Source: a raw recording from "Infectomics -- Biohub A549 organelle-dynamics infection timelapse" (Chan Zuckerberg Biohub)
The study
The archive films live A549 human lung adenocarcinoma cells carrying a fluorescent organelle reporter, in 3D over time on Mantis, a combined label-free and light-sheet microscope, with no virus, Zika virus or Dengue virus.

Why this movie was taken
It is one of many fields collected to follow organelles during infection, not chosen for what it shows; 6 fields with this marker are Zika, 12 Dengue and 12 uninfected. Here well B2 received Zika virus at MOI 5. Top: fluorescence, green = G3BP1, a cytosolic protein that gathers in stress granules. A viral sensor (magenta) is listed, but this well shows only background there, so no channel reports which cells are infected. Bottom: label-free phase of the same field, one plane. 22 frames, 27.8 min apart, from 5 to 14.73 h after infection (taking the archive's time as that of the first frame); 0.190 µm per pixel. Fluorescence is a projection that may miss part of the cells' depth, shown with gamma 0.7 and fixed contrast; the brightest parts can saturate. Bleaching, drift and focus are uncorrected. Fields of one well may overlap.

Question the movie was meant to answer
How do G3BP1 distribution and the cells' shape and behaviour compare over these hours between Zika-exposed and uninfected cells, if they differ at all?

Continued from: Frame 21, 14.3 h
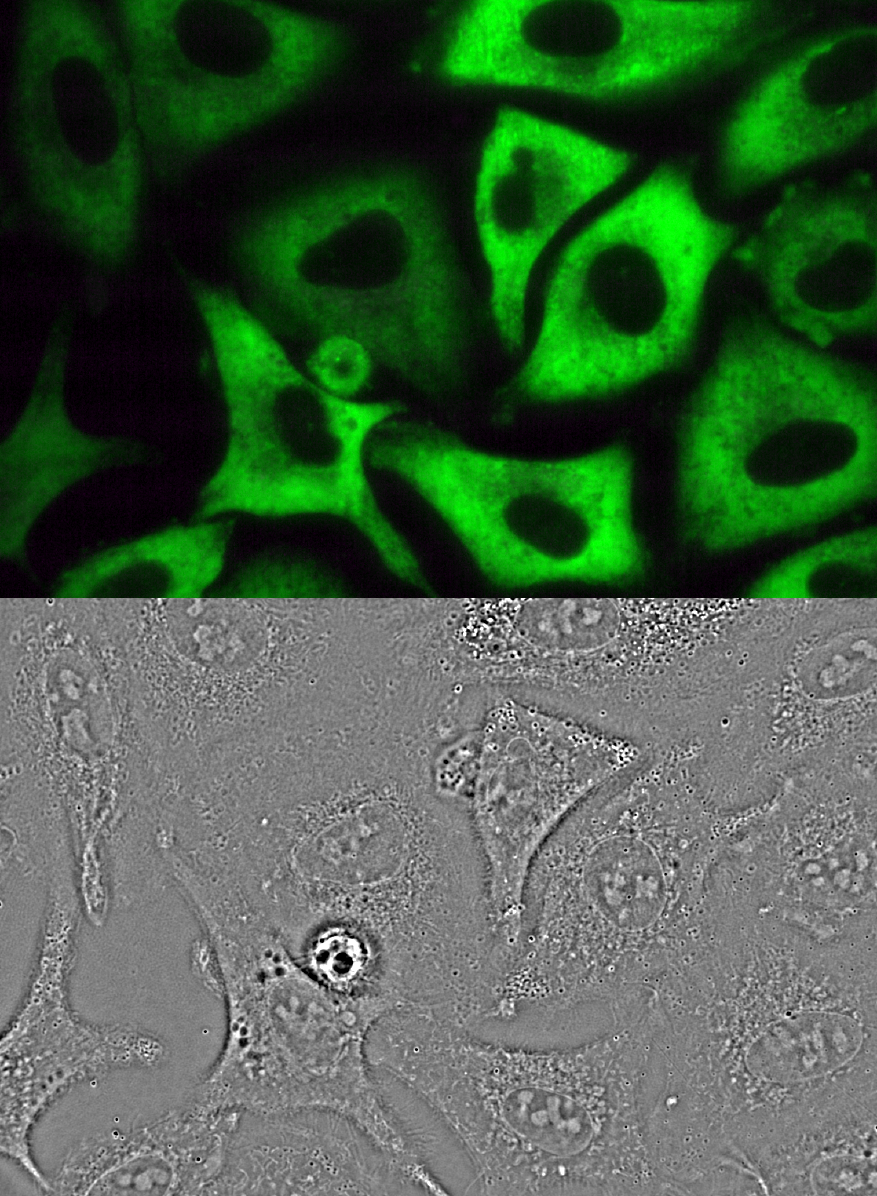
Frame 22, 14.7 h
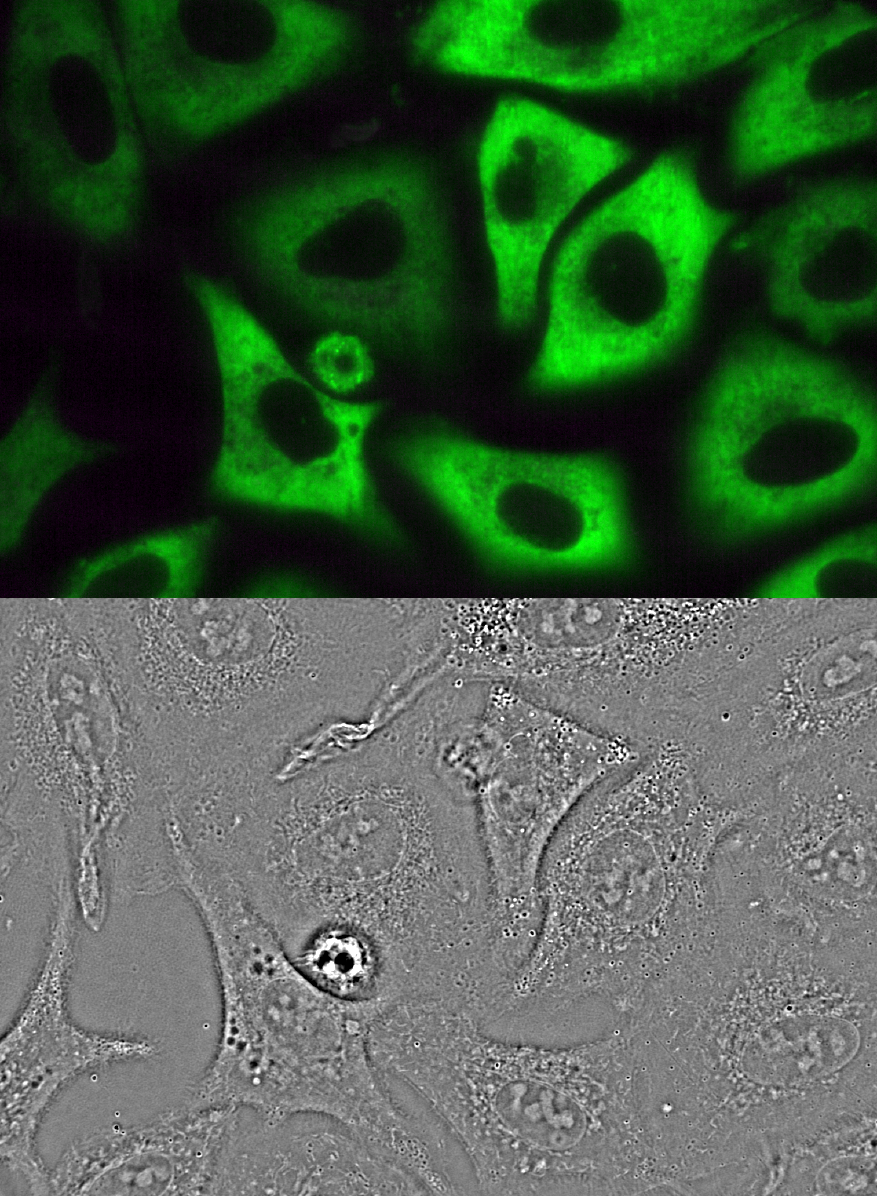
The vesicle-rich cell at the top sends out a long, crumpled fold over or along the dim central cell within one interval. Phase shows a folded strip about 40 µm long running down and left from its lower edge, while G3BP1 in the cell's left end also reaches further. Rapid actin-driven ruffling or a thin margin folding back could have made it; the strip carries only faint G3BP1, as expected for a thin sheet. A similar strip arises just as quickly in an uninfected field, so it is not a sign of Zika.

The compact cell keeps its dark vacuoles and contact with the round body. Its tail and the neighbour's tip lose G3BP1 signal but persist in phase, so a focus shift, not retraction, probably explains this loss.

The round body's G3BP1 ring now contains several bright specks, more than the one or two seen since about 12.4 h. They could be condensates, or cytoplasm squeezed between vacuoles and seen in better focus; the movie cannot decide.

In the spread cells, G3BP1 stays diffuse to the end apart from single spots beside nuclei, as in uninfected fields. This fits no stress response, suppressed granule assembly or simply uninfected cells; an infection readout is needed.

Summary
Migrating A549 cells push ruffled sheets forward, probably by actin assembly, and pull in the rest of the body, while G3BP1 stays dispersed in the cytosol unless stress drives it into granules. From 5 to 14.7 h these cells repeatedly reshaped and G3BP1 stayed diffuse. The only spots in spread cells were single ones beside a few nuclei; the upper-right cell's was present from start to end. The compact cell, which already held G3BP1-excluding vacuoles, reached a round, blebbed body by 5.5 h as those vacuoles grew. It became three-armed by 7.3 h, a spindle by 10.1 h and taut and concave-sided by 12.9 h, then advanced again by 14.3 h, pulling a thin tail. It never visibly engulfed the body, which shrank, mostly by about 11 h, lost most projections and ended as a G3BP1 ring around vacuoles. Neighbours traded protrusions for retractions and partly closed the central gap by 11.5 h. A right-edge cell rounded at 8.2 h and respread by 8.7 h, possibly a mitosis. No spread cell visibly lysed.

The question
This movie answers the question only partly. For this Zika-exposed field, it shows no sustained stress-granule response: G3BP1 is diffuse in the spread cells at 5.0, 7.3, 10.1, 12.9 and 14.7 h. The cells remain adherent and motile, with clear nucleoli and no widespread rounding or detachment. Two uninfected fields, both from one well, look alike in these respects: G3BP1 is diffuse, some cells keep a single spot beside the nucleus for hours, and folded strips and rounded dividing cells also occur. They are more crowded, so motility cannot be compared fairly. So no difference is evident, but fields from one well per condition cannot exclude one, and without a working sensor the exposed cells could be infected, uninfected or mixed. Suppressed granule assembly and absence of stress therefore look alike here. Granules lasting less than the 27.8 min interval, or lying outside the projected depth, could also be missed.

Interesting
1. The round body retained G3BP1 for almost 10 h while its blebs and spikes gave way to a vacuole-centred ring, with bright specks increasing from about 12.4 h. It may be a slowly dying cell or an anucleate fragment. I am confident of the remodelling but not of its cause. DNA, caspase and membrane-permeability dyes, with viral RNA staining, could distinguish these.

2. The compact cell's vacuoles were present before it met the body, reached about 3.5 µm at 5.9 h and were still there as smaller vacuoles at 14.7 h. Macropinocytosis is possible, but one vacuole took over an hour to shrink, so swollen endosomes are equally open. Fluorescent dextran uptake, Rab5/LAMP1 markers and EIPA would test this, with matched uninfected cells to test any link to Zika.

3. Long, folded, G3BP1-poor strips formed within single intervals, at upper left by 6.4 h and from the vesicle-rich top cell at 14.7 h. The first was still visible at the end, over 8 h later, longer than I would expect of an ordinary ruffle, so a folded-back lamella is at least as likely. Faster 3D imaging with actin and membrane markers would show their origin.

